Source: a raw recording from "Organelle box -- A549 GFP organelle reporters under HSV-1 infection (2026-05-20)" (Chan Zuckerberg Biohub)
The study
Live A549 human lung adenocarcinoma cells, each well carrying one GFP-tagged organelle marker, are filmed uninfected or infected with mCherry-tagged herpes simplex virus 1 at MOI 3. The collection allows organelles to be compared with and without infection.

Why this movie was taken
It is one field of an uninfected control (well A2; 9 control fields and 16 infected fields have this marker). Top left: GFP-GOLGA2, a Golgi apparatus marker, as a maximum projection that may not span the cells' whole depth. Top right: label-free phase, one plane. Bottom left: the virus's mCherry channel, one plane; no virus was added here. Bottom right: Hoechst (DNA), one plane. Spinning-disk confocal, 0.349 µm per pixel. There are 8 frames, 3 h apart, at 0 to 21 h after virus was added to the infected wells; cells can move, divide or detach unseen between frames. Fluorescence is reduced in size, shown at fixed contrast with gamma 0.7, and the brightest parts can saturate. Bleaching, drift and focus are not corrected. Fields of one well may overlap and are not independent replicates. The recording was not chosen for what it shows and may be uneventful.

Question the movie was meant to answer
Without virus, how do the Golgi marker, the nuclei and the cell layer look over 21 h, and does anything change, as a baseline for the infected wells?

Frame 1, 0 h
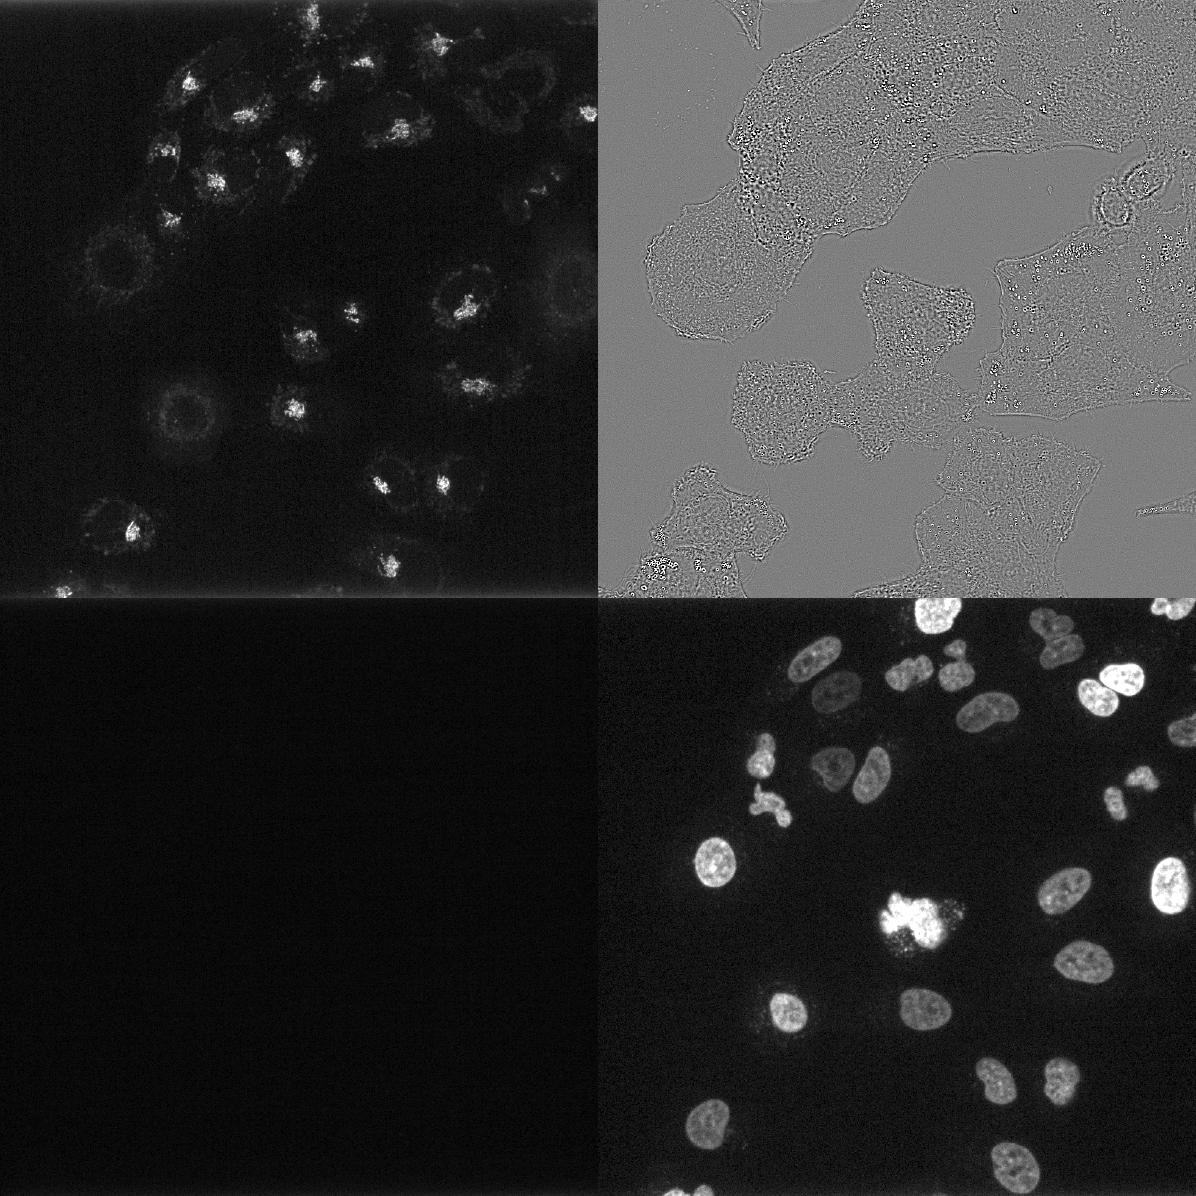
These are A549 lung epithelial cells carrying GFP-tagged GOLGA2 (GM130), a cis-Golgi matrix protein that helps tether incoming vesicles and link stacks into a ribbon. In interphase, dynein normally gathers this ribbon beside the centrosome along microtubules, and in mitosis it disperses and then rebuilds. HSV-1 is known to disrupt the Golgi, so this uninfected well shows how much change arises without virus.

The cells form flat, spread islands with open gaps, leaving room to migrate and divide. Most hold one compact, granular Golgi against the nucleus, with faint GOLGA2 puncta around the nuclear rim, as expected of interphase cells. Two rounded, adjoining cells at the edge of the right-hand island have small, irregular nuclei and scattered GOLGA2 fragments; they are probably daughters of a recent division, still reassembling their Golgi.

The population is already mixed. Several cells with strongly Hoechst-stained nuclei show only a dim perinuclear GOLGA2 haze; they may express little marker or have a dispersed Golgi, and simultaneous prophase in all of them seems unlikely. Other nuclei are lobed, and one central cell has a very bright, ragged DNA mass with surrounding specks, yet lies in a spread island, so abnormal division or early death remains open. The mCherry channel is dark, as expected without virus.

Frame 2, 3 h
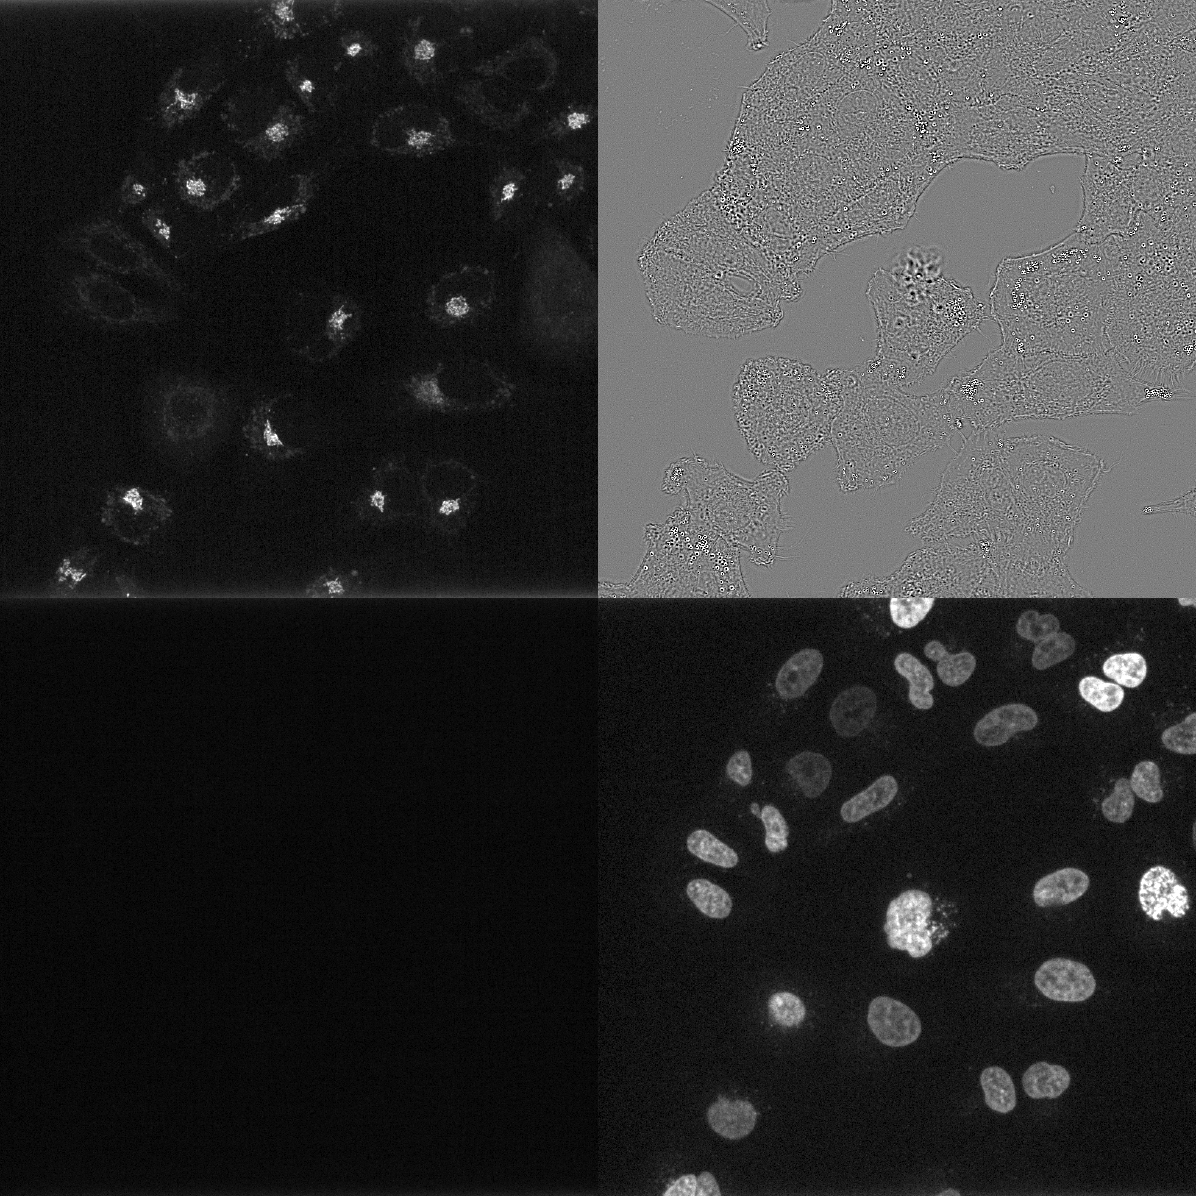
The cells are cycling normally without virus. The rounded pair at the right-hand island's edge has flattened, with larger nuclei and a compact GOLGA2 patch beside each, supporting the reading of daughters that rebuilt their Golgi, probably as microtubule transport and vesicle fusion resumed.

At the left tip of the upper island, a strongly Hoechst-stained nucleus has given way to two smaller ones, with a new boundary between their cells: a division completed unseen. Both daughters keep dim perinuclear GOLGA2, as their parent did, so low expression or persistent dispersal fits better than a mitotic Golgi. In another dim-GOLGA2 cell, at the right edge, chromatin has condensed into coarse threads and the perinuclear ring has become a diffuse haze, indicating prophase or prometaphase.

The central cell's DNA mass is smoother and dimmer but still has specks. Its two GOLGA2 patches are now one, which favours a living, abnormal cell, although a cluster of vesicles or blebs at its edge leaves injury possible. mCherry remains dark.

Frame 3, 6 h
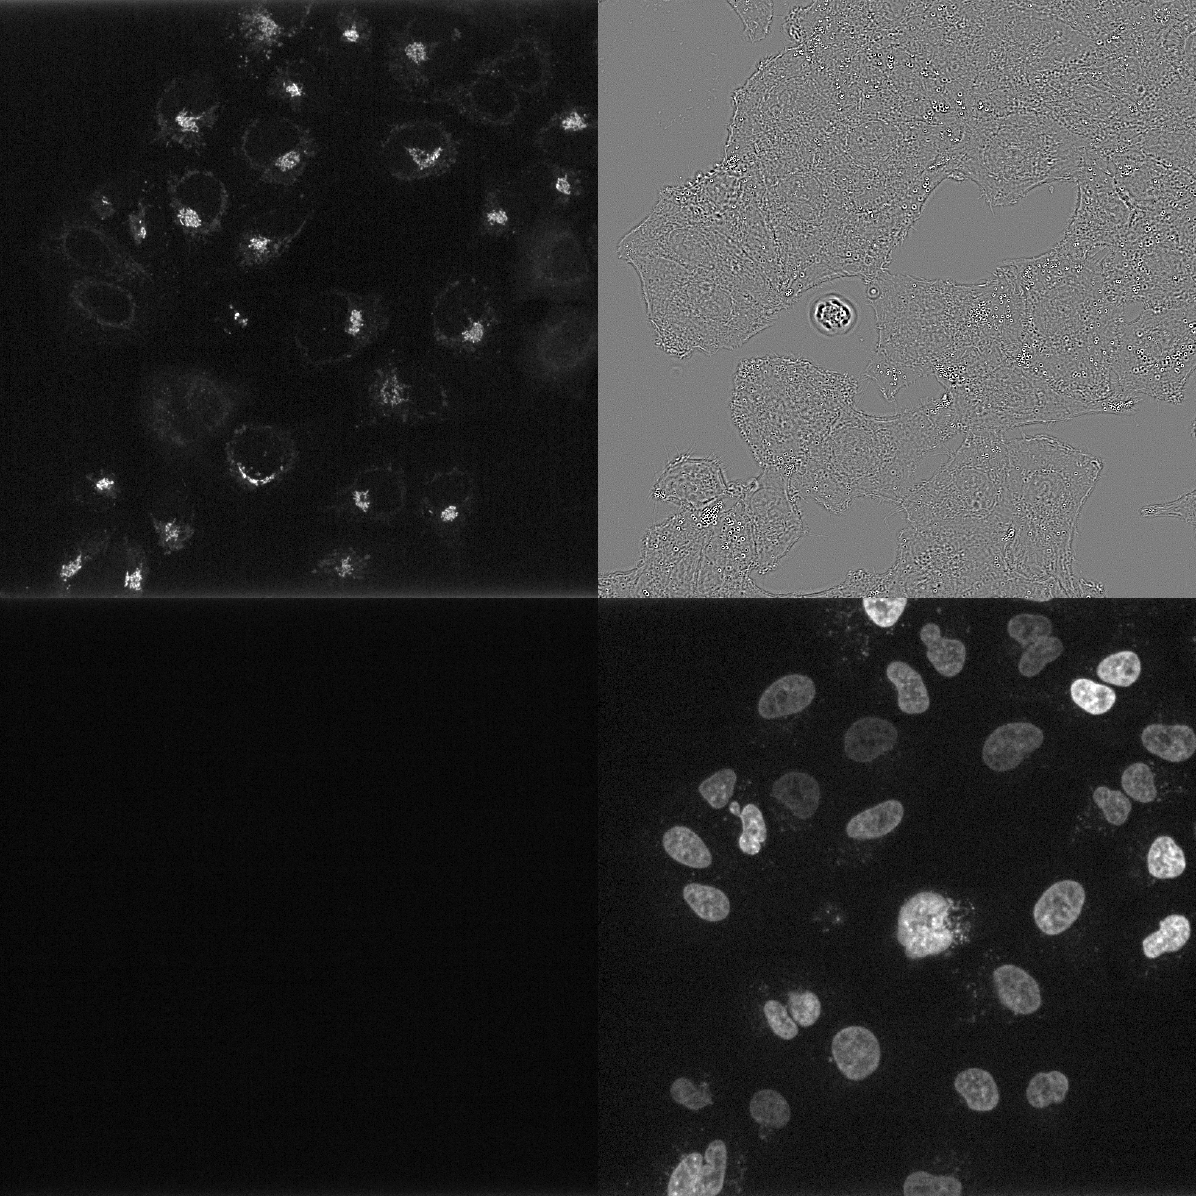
The uninfected cells keep dividing, and the Golgi phenotype passes to daughters. The right-edge cell with condensed chromatin has become two smooth nuclei, each with about half its Hoechst signal and the same dim GOLGA2 haze. That haze is therefore a lasting trait rather than a mitotic Golgi. It contains no focal patch even in the projection, so these cells probably make little or no tagged GOLGA2, and the haze may be largely cell background. At lower left, one ragged nucleus and one GOLGA2 patch have become two of each, probably another division, this time with compact Golgi restored within 3 h. A dim-GOLGA2 cell nearby now shows two touching nuclei without a clear boundary: perhaps failed cytokinesis, or lobes previously out of plane.

The central nucleus is rounder and intact. Its Hoechst specks overlie its GOLGA2 patch, and fainter specks appear near other cells' Golgi, so dye-loaded lysosomes near the centrosome now fit better than DNA fragments.

The vesicle cluster has left that cell. A rounded body with GOLGA2 fragments and little DNA lies nearby, possibly that debris. Cells have spread, narrowing gaps; in one, GOLGA2 now lines the nucleus as a crescent. mCherry stays dark.

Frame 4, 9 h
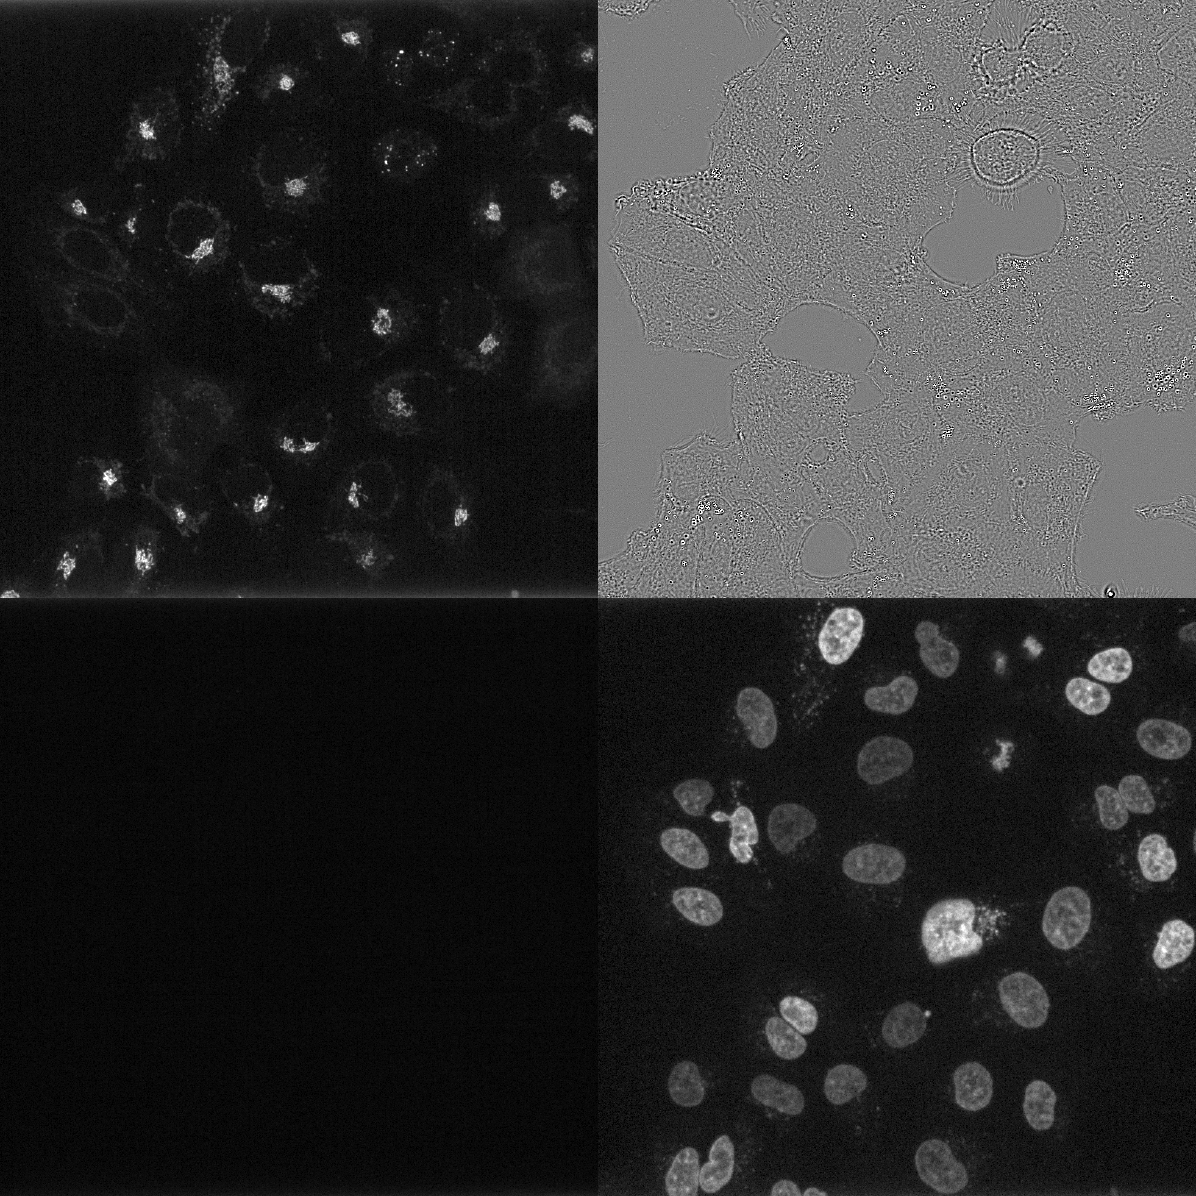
Two cells near the top of the field are now in mitosis, giving this movie's clearest view of Golgi breakdown without virus. One has rounded up on retraction fibres, with chromatin in an irregular, plate-like mass. The other, which held two touching nuclear lobes and one Golgi at 6 h, has separated two compact chromatin masses within a pinched, blebbing outline, in late anaphase or telophase. In both, the gathered GOLGA2 patch has become scattered puncta. In other cells, CDK1 phosphorylation of GM130 releases the tether p115 [PMC9263219], which helps drive this fragmentation.

An interphase Golgi can scatter too. A strongly Hoechst-stained cell moving in from the top edge at the left has an intact nucleus, yet its GOLGA2 patch, already loose at 6 h, is now strung out as many puncta beside it.

Recovery is also quick: the cell with the GOLGA2 crescent has probably divided unseen, leaving two smaller nuclei, each with a gathered Golgi. A Hoechst speck beside one could be a micronucleus.

The touching nuclei persist within one GOLGA2 haze, favouring a binucleate cell. The central cell's Hoechst specks still overlie its Golgi; equally bright Golgi elsewhere lack specks of that strength, arguing against bleed-through. The rounded body has gone, consistent with loosely attached debris. Cells have enclosed that gap, and mCherry stays dark.

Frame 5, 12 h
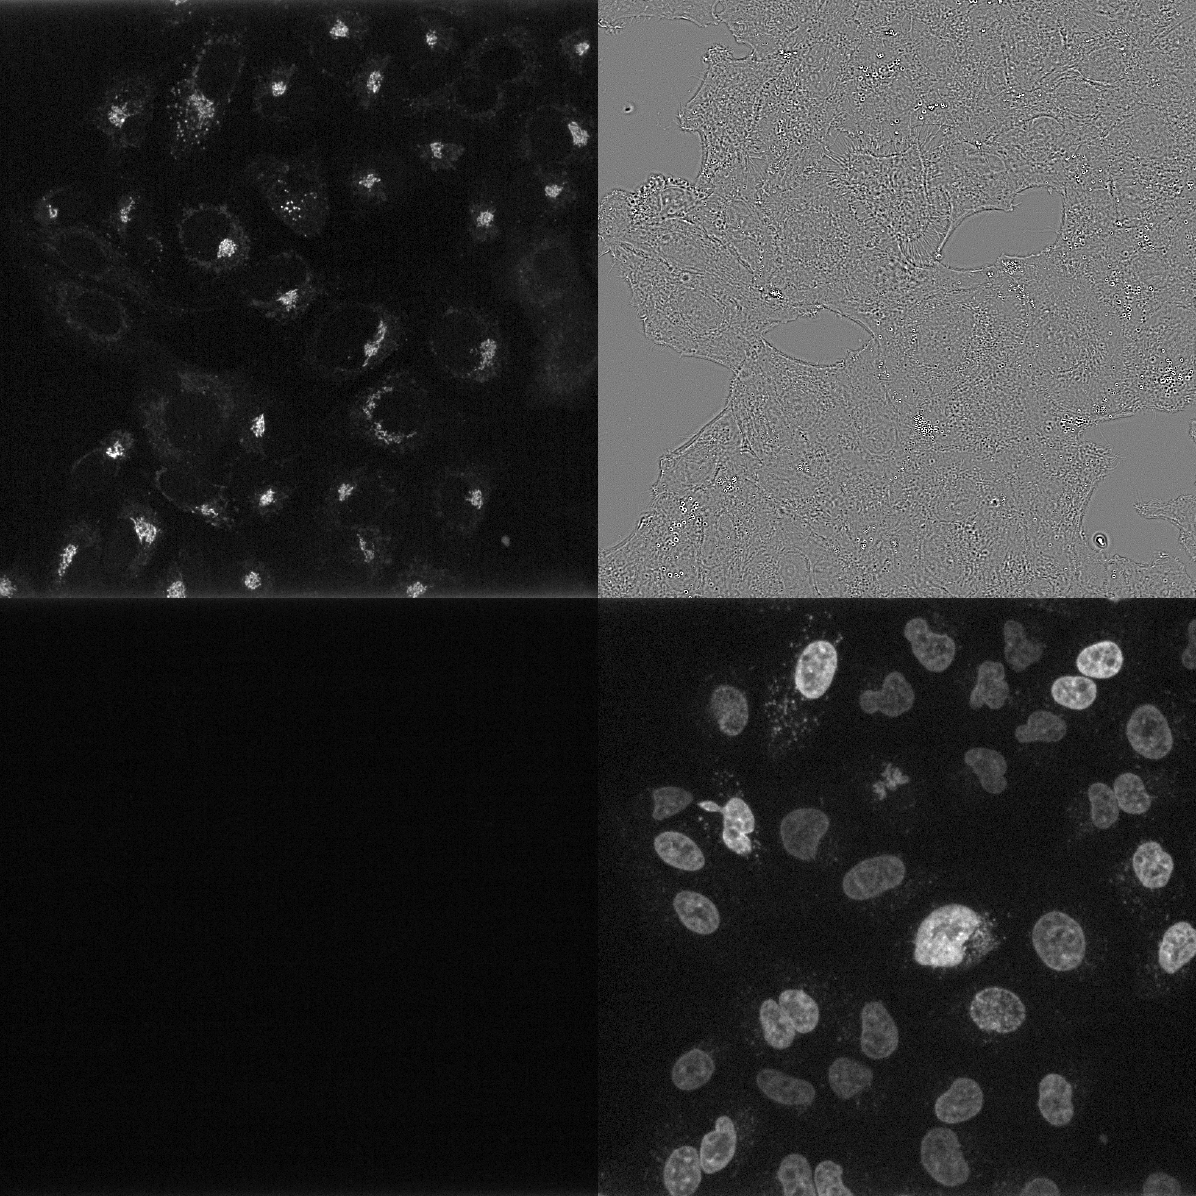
The uninfected Golgi completes its mitotic cycle within one interval. Both cells dividing at 9 h have given four small, lobed nuclei, each with a compact GOLGA2 patch in place of scattered puncta. Probably mitotic phosphorylation has been reversed, allowing vesicles to tether and fuse again while dynein gathers the stacks at the centrosome.

Just to the left, another cell has entered mitosis, probably prometaphase: its chromatin is clumped and its patch has become puncta in a haze. Below and right of the central cell, a nucleus has become granular while its Golgi spreads into a crescent. This could be late G2 or early prophase, when ribbons are known to unlink; the 6 h crescent likewise preceded a probable division.

The possible micronucleus is no longer visible, so that reading is unsupported, although it may have left the plane. The touching nuclei remain together. Spreading cells have closed the lowest gap and narrowed the others; mCherry stays dark.

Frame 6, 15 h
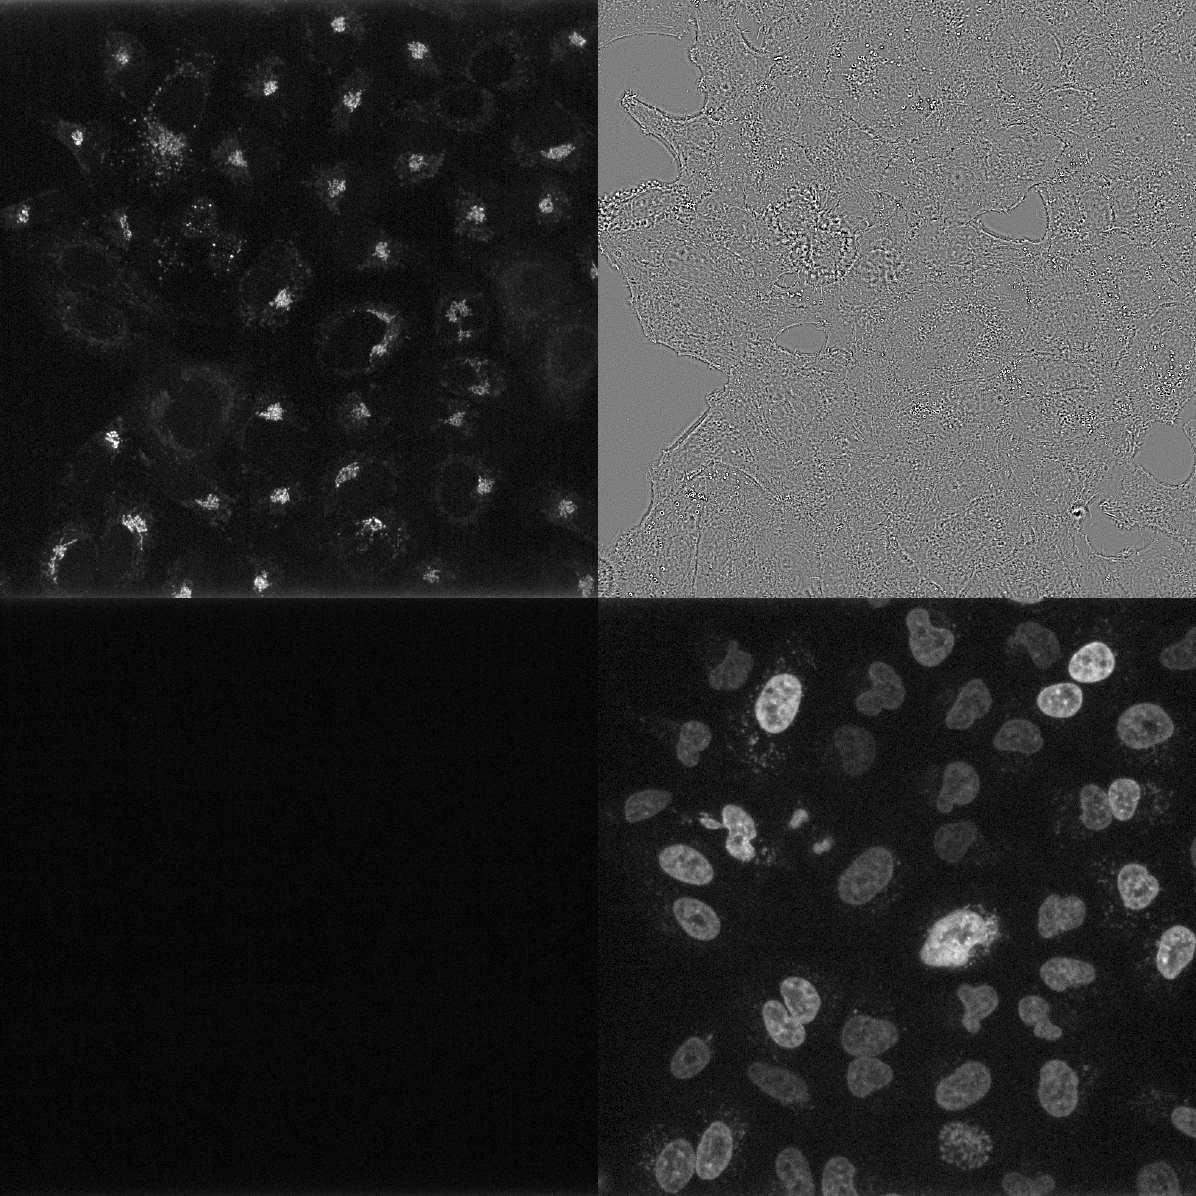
The 12 h crescent reading is now supported: the cell with a granular nucleus and unlinked GOLGA2 ribbon has become two lobed nuclei, each with a compact patch, so ribbon loosening probably marked G2 or prophase. The larger-nucleus cell above it has also apparently divided, but its daughters' Golgi remain patchy and spread, perhaps still relinking. The prometaphase cell has probably given the two dim, separated nuclei on either side of its former site, each with a gathered Golgi.

To its left, a cell with a compact Golgi at 12 h is now in late anaphase or telophase, rounded and blebbing, its GOLGA2 reduced to puncta around two chromatin masses. Near the bottom, another nucleus has become coarsely granular as its Golgi loosens, probably prophase.

Dispersal is not exclusively mitotic: the upper-left cell with the intact, strongly Hoechst-stained nucleus has kept its GOLGA2 scattered since 9 h, spread over roughly three times the radius of a compact Golgi, with no sign of chromatin condensation. The touching nuclei and central cell persist. Gaps keep narrowing, and mCherry stays dark.

